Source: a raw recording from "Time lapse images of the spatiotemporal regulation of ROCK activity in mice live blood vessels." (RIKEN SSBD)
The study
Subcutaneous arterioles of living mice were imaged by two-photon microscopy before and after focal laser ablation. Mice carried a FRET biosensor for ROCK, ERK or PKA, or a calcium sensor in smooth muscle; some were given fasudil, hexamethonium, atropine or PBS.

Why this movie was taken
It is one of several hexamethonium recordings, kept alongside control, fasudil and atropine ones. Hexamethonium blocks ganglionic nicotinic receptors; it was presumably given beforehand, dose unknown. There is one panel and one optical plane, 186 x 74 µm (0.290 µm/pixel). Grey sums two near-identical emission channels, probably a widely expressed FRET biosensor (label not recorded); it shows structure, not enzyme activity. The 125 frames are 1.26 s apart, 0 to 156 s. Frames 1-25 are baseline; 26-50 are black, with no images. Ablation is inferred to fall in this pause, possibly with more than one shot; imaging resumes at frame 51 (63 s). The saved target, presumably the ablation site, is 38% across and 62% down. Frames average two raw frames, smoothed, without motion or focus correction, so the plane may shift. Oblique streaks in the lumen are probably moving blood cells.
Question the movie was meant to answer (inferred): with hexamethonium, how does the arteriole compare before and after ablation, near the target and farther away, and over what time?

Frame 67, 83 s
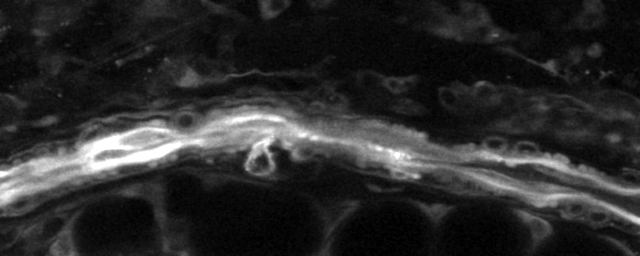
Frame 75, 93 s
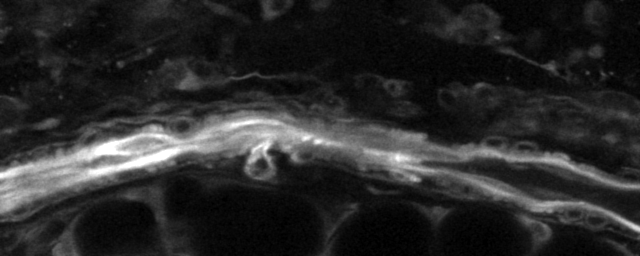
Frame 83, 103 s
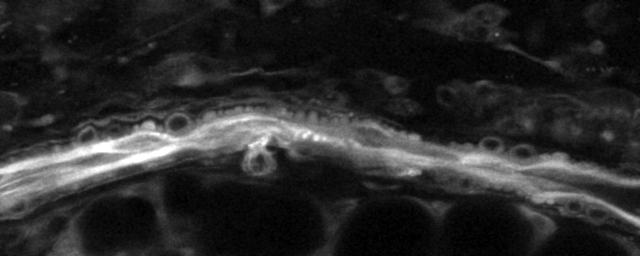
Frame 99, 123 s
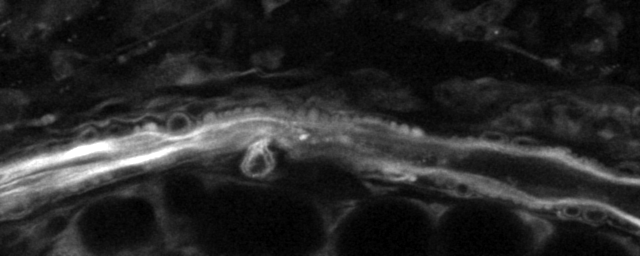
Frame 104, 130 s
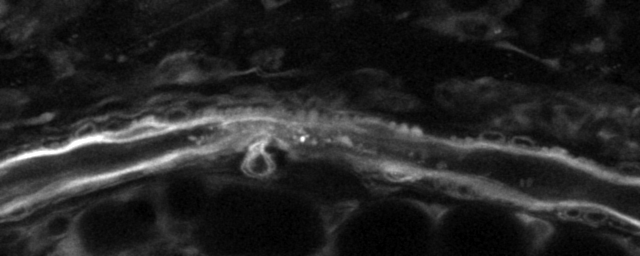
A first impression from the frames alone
The far segment constricts a second time, closing outward from the wound, then reopens almost at once along its length. The frames show a dark lumen at 83-97 s, lost by 103-107 s. Lining folds and rounder outer profiles return, and the lumen is back by about 113-116 s. The notes' measurements put the outward closure at about 8-10 µm/s and the reopening along most of the segment within about 3 s. A single shot followed by passive recovery would not predict a full relapse. Inference: a wall-borne or diffusing constrictor signal could set the closing order, and returning pressure the near-simultaneous opening. A muscle calcium oscillation, a pressure dip or a lumen already narrower near the wound are alternatives. The other side was already shut, so it cannot show whether the relapse was local or systemic.

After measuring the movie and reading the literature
Injured arteriole reopens, then shuts a second time
In one of six recordings, a small skin artery that had begun to reopen after a laser wound shut again for a few seconds, starting at the end nearer the wound and spreading outward, and then reopened; one other recording showed a similar second closure without a reliable spreading order.

The wounded arteriole did not simply recover. To the right of the wound its lumen appeared at about frame 65 and reached 7-11 um over much of the segment. It shut again over frames 78-86 and then reopened. The outer wall narrowed and widened with it, from 15.7 to 10.1 and back to 13.0 um at x=520. Left fat showed no matching event, although the upper tissue shifted slowly by about 5 pixels. Averaging two raw frames blurs timing by about one frame (1.26 s), less than the 4.5 s delay measured, and the long black pause lies well before the event. Processing or excerpting is therefore very unlikely to have made it.

Closure ran outward. It did so at 7.4 um/s over 18 sites, at 6.3-6.8 um/s over eight finder settings, and at 8.6 um/s by brightness; lumen width as a covariate did not remove it. This is one event in one vessel, and neighbouring sites are not independent.

Reopening order is unresolved. Lumen width returns first at the far end, but half-recovery of brightness runs from near to far. I had first read this as a reversal, and as evidence for a threshold on graded tone. The recheck does not support that, and I withdraw it.

A second closure occurred in 2 of 6 movies: this one and an atropine-treated vessel, 4c. In 4c the right limb shut at about frames 80-82 and reopened at about 88-90. Its closing order is not robust by width, and its reopening is near-first or uniform. Its collapse coincided with a sudden opening of the opposite limb, which hints at redistribution of pressure or flow. In the main movie the opposite limb opened about 20 s after the relapse began, with no effect on the right. Two hexamethonium vessels (4b, 7f) recovered without relapse. 7c is ambiguous, and control 2a's branch closure may be its first. Control 3b and fasudil were not opened.

The cause is untested. Renewed contraction spreading outward is my slight favourite (about 45 %). A pressure fall acting on graded tone is close behind (about 35 %). Calcium, pressure, flow and an uninjured neighbour were not available, and those are the tests the claim needs.

The source paper was not found. The nearest opened paper, PMC9481242, triggers focal constriction of mouse arterioles by light and sees little spread. What is left as new is narrow: a relapse after a focal wound, spreading outward in one vessel. Simultaneous calcium and line-scan flow would decide: calcium rising first favours contraction, flow falling first favours lost pressure.

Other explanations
1. Wall tone graded towards the wound, with a temporary fall in filling pressure moving the open/shut boundary: about 35 %. For: far-first lumen reappearance by width in the main movie; shut limbs snap open elsewhere (7f, 4c, main left limb); in 4c the far right end collapses at frames 80-82, as the left limb goes from 7.5 to 11.9 um in one frame. Against: the 4.5 s delay between equal-width sites needs unequal tone that was not measured; by brightness the reopening is near-first; in 4c reopening is near-first or uniform (rho 0.59-0.82 by width); in the main movie the left limb opens only at 103-106 and the right does not shut then.
2. Pressure dip alone, uniform wall: about 10 %. Against: the same delay, with width as covariate.
3. Spontaneous vasomotion: about 5 %. For: one close-open cycle. Against: one event only; hexamethonium abolished vasomotion in mouse ear (PMC4188025), another bed.
4. Focus shift, drift, splice or averaging: under 2 %. The upper tissue does shift about 5 px, but static left fat holds at r=0.94-0.95 and the outer wall narrows and recovers.
5. Narrow near-wound lumen vanishing first: may contribute within 63 um, but not for the equal-width sites.
6. Another laser shot while recording: unlikely; no flash or new lesion seen, but no laser log exists.

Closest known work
All opened papers were read only at keyword passages.
Nearest: PMC9481242 (opened): optogenetic constriction of mouse pial arterioles in vivo. Same: focal two-photon trigger, transient constriction. Differs: no wound, little spread along the vessel, no second closure described in the passages read.
PMC4188025 (opened): mouse ear arterioles. Same: in vivo diameter, hexamethonium. Differs: uninjured, synchronous vasomotion without propagating calcium waves, abolished by hexamethonium.
PMC7431600 (opened): conducted constriction in isolated perfused renal afferent arterioles, decaying with distance. Differs: diameters averaged over 30 s, so no comparable speed; no relapse.
PMC11406265 (opened): laser rupture of brain capillaries; upstream constriction from 10 min to 21 days, unrelated to distance from the wound. Differs: vessel and time scale.
PMC8395146 (not opened): microvasospasms after subarachnoid haemorrhage; abstract only.
Left as new: an arteriole relapsing tens of seconds after a focal wound, with closure spreading outward in one vessel.

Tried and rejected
Withdrawn on recheck: that reopening reverses the order of closing. Width supports it, brightness contradicts it, and 4c reopens near-first or uniformly. Also withdrawn: that 4c closes near-first; by width, rho is -0.12 to 0.50 over 8 settings, and the covariate fit changes sign (-0.26 to +0.21 s/um); only summed brightness is near-first (rho 0.85).
Rejected: focus shift, drift and splice; a taper alone. The idea that opening of one limb shuts the other fits 4c but fails in the main movie.
Not counted: the late narrowing in 7c (frames 95-104), confined beside the clot and noisy.
Measurement failures: width values on the left limb of 4c after frame 88 and zeros at x=510 there before closure; outer width at x=540 and in baseline frames. 4b and 7f were judged by eye from kymographs, which show closure clearly when present.

